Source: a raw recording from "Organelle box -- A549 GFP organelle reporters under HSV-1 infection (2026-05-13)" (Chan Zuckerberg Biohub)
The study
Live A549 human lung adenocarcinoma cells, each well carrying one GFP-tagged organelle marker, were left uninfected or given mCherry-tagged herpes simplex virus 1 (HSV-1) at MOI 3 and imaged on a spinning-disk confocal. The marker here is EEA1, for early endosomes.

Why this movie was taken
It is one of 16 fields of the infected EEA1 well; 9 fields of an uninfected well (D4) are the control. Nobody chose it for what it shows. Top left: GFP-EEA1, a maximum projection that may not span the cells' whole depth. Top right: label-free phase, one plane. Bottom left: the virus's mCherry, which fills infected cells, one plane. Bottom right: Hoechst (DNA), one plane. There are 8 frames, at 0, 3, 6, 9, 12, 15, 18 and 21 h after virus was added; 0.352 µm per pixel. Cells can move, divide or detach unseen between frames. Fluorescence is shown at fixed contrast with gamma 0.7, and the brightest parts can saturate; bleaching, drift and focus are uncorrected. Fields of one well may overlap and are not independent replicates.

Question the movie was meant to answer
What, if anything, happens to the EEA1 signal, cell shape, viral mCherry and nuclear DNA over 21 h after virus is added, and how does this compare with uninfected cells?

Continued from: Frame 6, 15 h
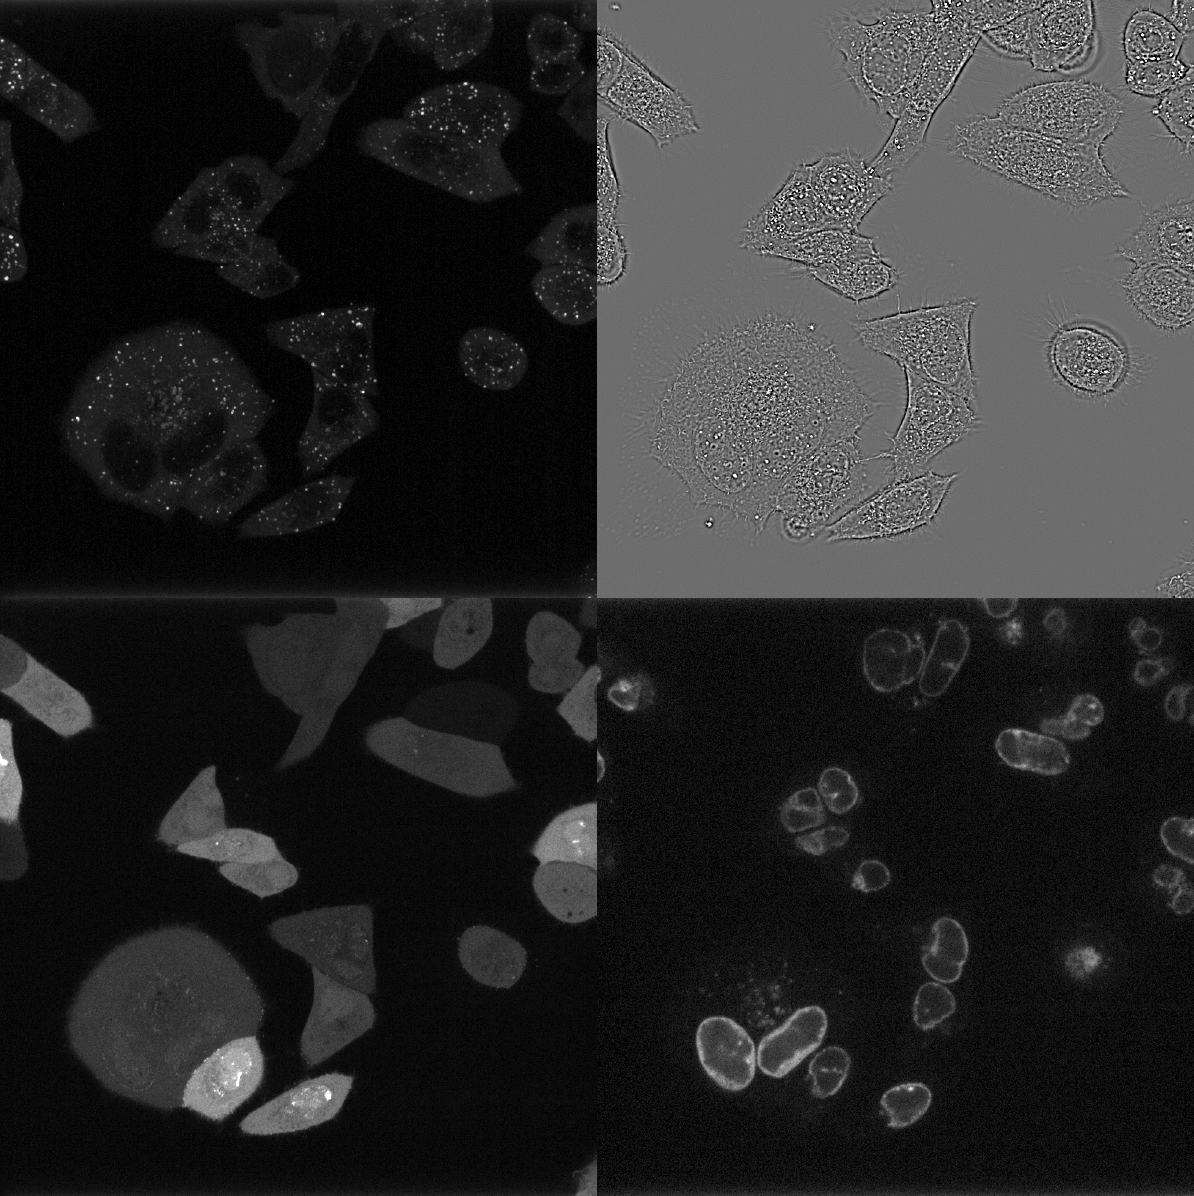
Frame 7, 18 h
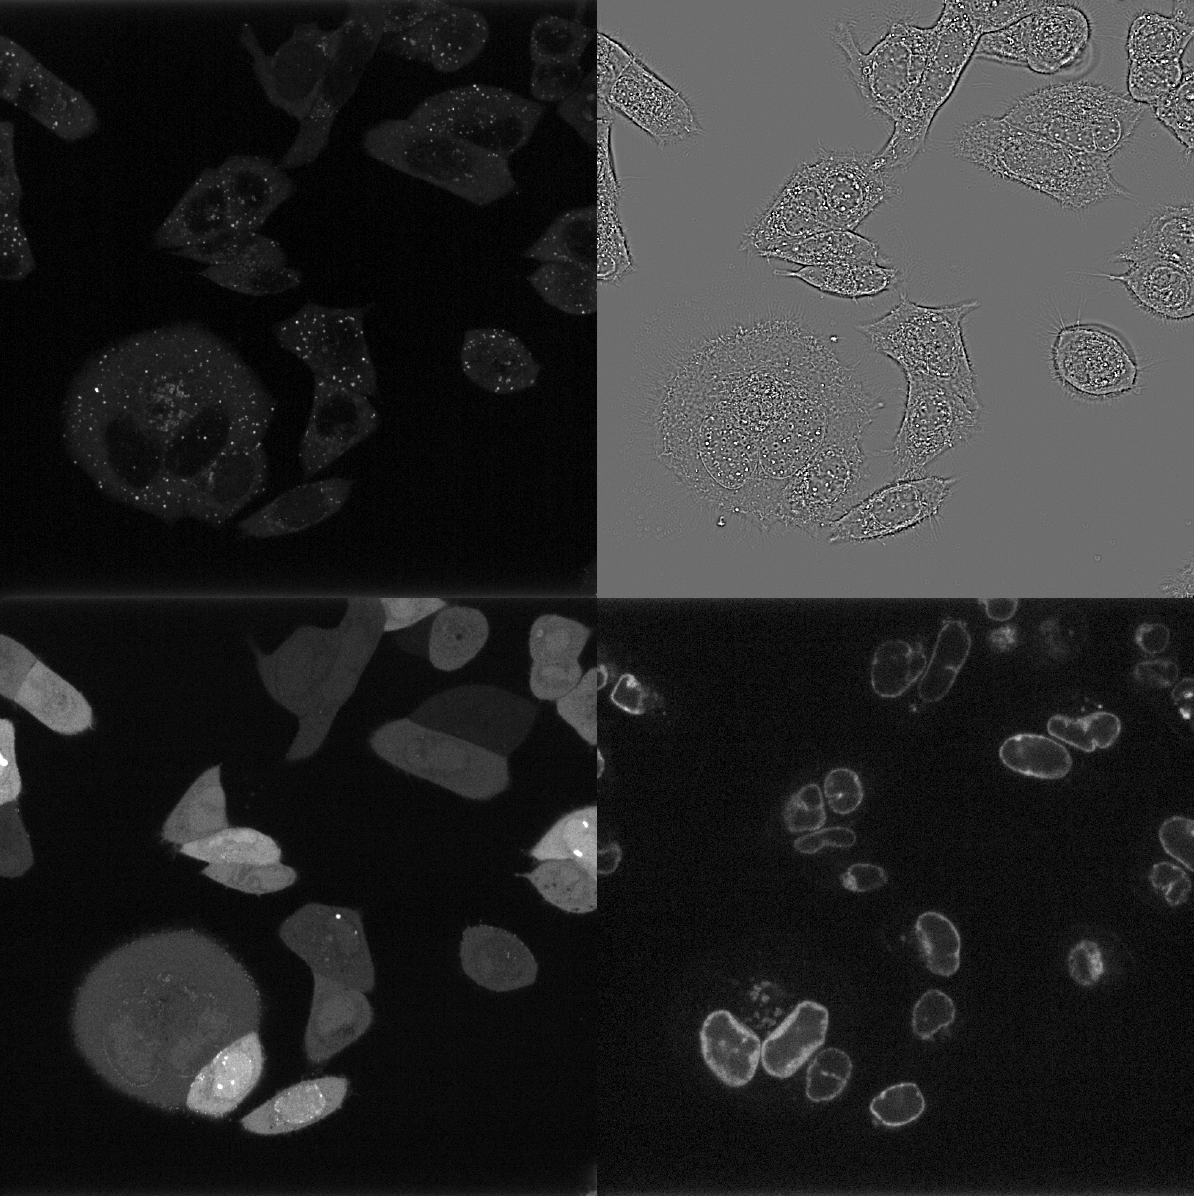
HSV-1 infection now splits by stage. Viral mCherry is nearly flat in the early-positive bright cells, but still rises in the giant cell, the central island and the late starters: the recently divided pair and the fainter upper-right cell. Elongated nuclear foci in the cell beside the giant cell become compact spots, by coalescence or continued assembly. In the upper right-hand island cell a new, very bright focus appears at the nuclear rim. In the giant cell, mCherry more clearly outlines the nuclei and speckles the zone between them, while EEA1 there becomes brighter and coarser. In other cells HSV-1 gathers early endosomes around a juxtanuclear assembly compartment [PMC7948757], so this may be such a site. However, the zone is also granular in Hoechst, so autofluorescent lysosomes may contribute. Its nuclei indent toward this zone.

In the upper-right pair, the fainter cell's mCherry nearly doubles, its EEA1 endosomes dim and its lobed nucleus now shows rimmed chromatin. Its area hardly changes, so compaction cannot explain this dimming; it probably follows its partner at a later stage of infection. The lowermost cell has lost most EEA1 puncta, whereas the giant cell and the isolated cell, still largely rounded, keep theirs. No cell visibly lyses.

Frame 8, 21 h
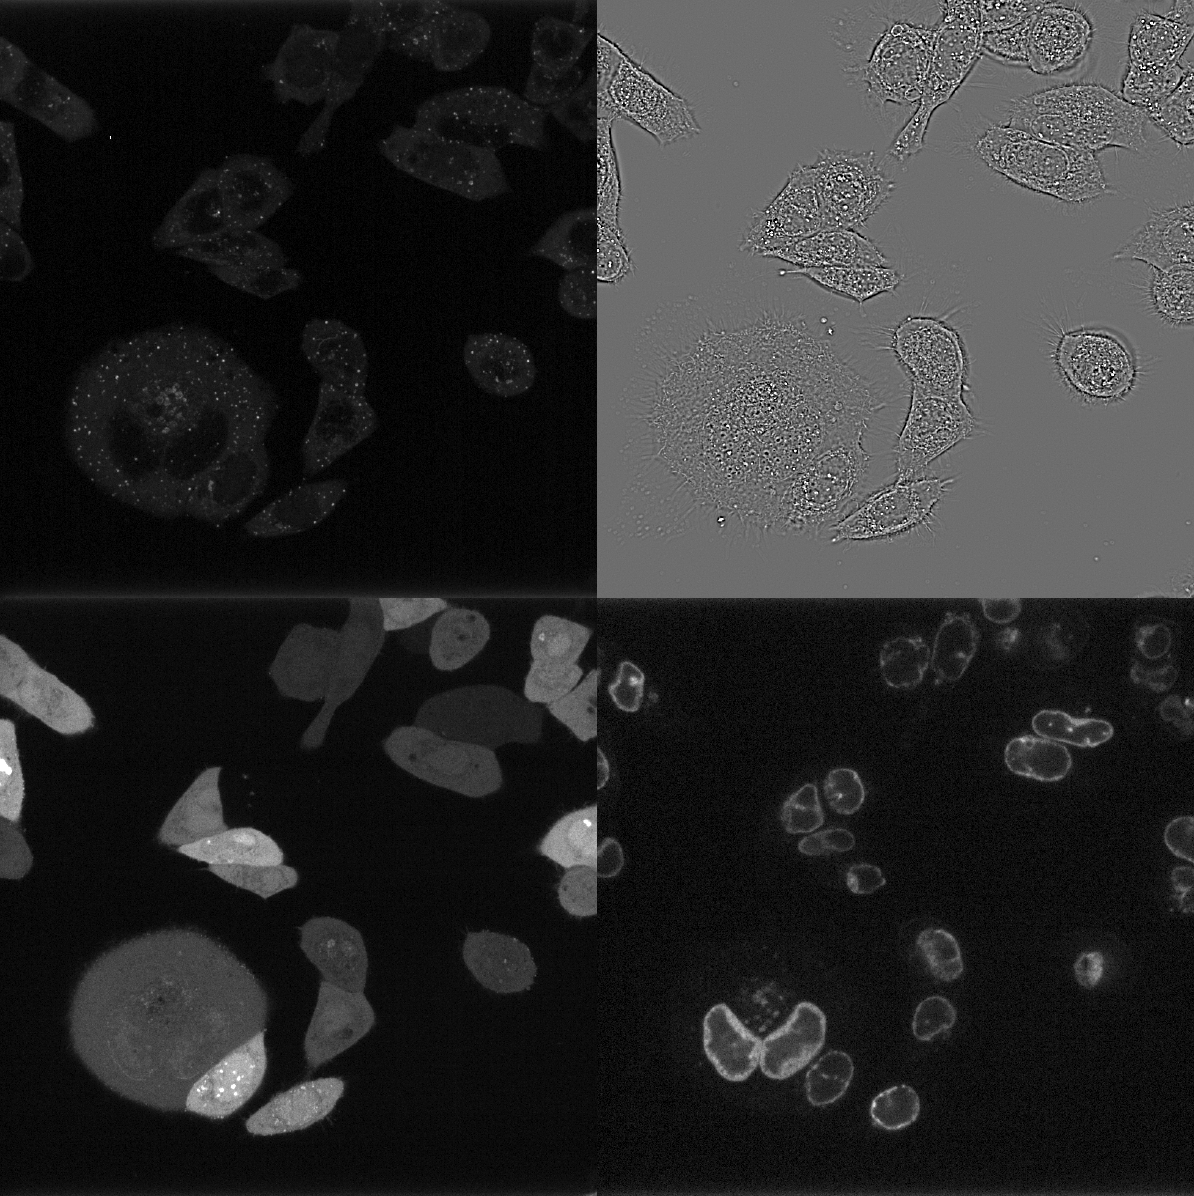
HSV-1-infected cells are still remodelling without visible lysis. In the bright cell beside the giant cell, viral mCherry foci multiply into about ten compact spots over the nucleus while diffuse signal stays nearly flat, favouring continued assembly over coalescence alone. The upper right-hand island cell contracts; the bright focus at its nuclear rim is no longer visible, and a dimmer nuclear cluster is seen instead. A focus crossing the single imaging plane could produce that change.

In the upper-right pair, the fainter cell's mCherry rises further, to nearly half its partner's level, and its lobed nucleus smooths and empties to a thin rim, so it is evidently infected, only later. The giant cell's nuclei bend further around the granular zone, perhaps under cytoskeletal or organelle pressure, and EEA1 stays concentrated there.

EEA1 puncta and haze dim across most cells. Uninfected endosomes keep their number and brightness to 21 h, so bleaching alone cannot explain the loss of puncta; endosome loss, EEA1 release or virus-driven host shutoff may. The haze falls in uninfected cells too, so it is weaker evidence. The giant cell still keeps many peripheral puncta. Infection thus brings chromatin margination, variable retraction and an uneven loss of EEA1 puncta.

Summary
HSV-1 delivers its DNA to the nucleus, where replication compartments displace host chromatin, while EEA1 marks the early endosomes that sort incoming cargo. At 0 h these A549 cells were spread, with many EEA1 puncta, textured nuclei and background viral mCherry. They began retracting by 3 h, before detectable mCherry, and by 6 h the islands had pulled into narrow bridges. mCherry appeared dimly at 6 h, as chromatin in the clearest nuclei formed rims around cavities, probably replication compartments. By 12 h most cells expressed mCherry and many nuclei were nearly empty; the giant cell had partly respread and its two nuclei had swollen. Bright mCherry foci appeared over nuclei by 9 h and spread to more cells; signal then flattened in the brightest cells while late starters kept rising. EEA1 puncta were sparse early in the upper cell, thinned later elsewhere, and were few by 21 h. The giant cell lost most between 3 and 6 h, then kept about 90. No cell visibly lysed.

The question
Viral mCherry rises from background (0–3 h) through dim (6 h) to widespread (12 h), with nuclear foci from 9 h; three uninfected fields stay at background. Chromatin moves from textured to rimmed (6–21 h), while uninfected nuclei stay textured, the most consistent difference. Cell-covered area falls from about 56% to 30% of the field, mostly by 6 h, with partial respreading of some cells; another infected field does the same, whereas uninfected cells spread or multiply to cover 77–86%. Detectable EEA1 puncta drop to about a tenth. Part reflects lost area, but density also falls several-fold, while uninfected density stays steady over 21 h. Bleaching alone therefore cannot explain it. Cytosolic EEA1 haze and early Hoechst brightness decline in uninfected cells too, so neither is infection-specific. Retraction and EEA1 loss thus accompany infection, unevenly between cells, but the control is one well, and EEA1 release, endosome loss and reduced synthesis remain indistinguishable.

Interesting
First, nuclear stage and mCherry level separate: the upper cell's nucleus empties early yet its mCherry plateaus low from 9 h, while far brighter cells keep internal strands. The fainter upper-right cell instead runs late: mCherry rises from 12 to 21 h as its nucleus empties and its puncta fade. Weak expression and late onset are thus different states, through host-cell differences or genome number. Confidence is moderate; stain ICP8 and late proteins, and count genomes by FISH.

Second, the giant cell's two nuclei empty together by 12 h, then bend by 21 h around a granular zone where EEA1 brightens. Shared cytoplasm may synchronise infection, and a centrosomal assembly compartment, which gathers early endosomes in other cells [PMC7948757], may press on softened nuclei. The bending is clear, its cause uncertain, and this is one cell; label centrosomes, Golgi and lysosomes, and depolymerise microtubules in more binucleate cells.

Third, mCherry foci in the cell beside the giant cell change from nuclear speckle (6 h) and two bright bodies (9 h), through an elongated form (15 h), to about ten compact spots (21 h), possibly capsid-protein assemblies or aggregates. Identity is uncertain; identify the tag, then use z-stacks, FRAP and correlative electron microscopy.

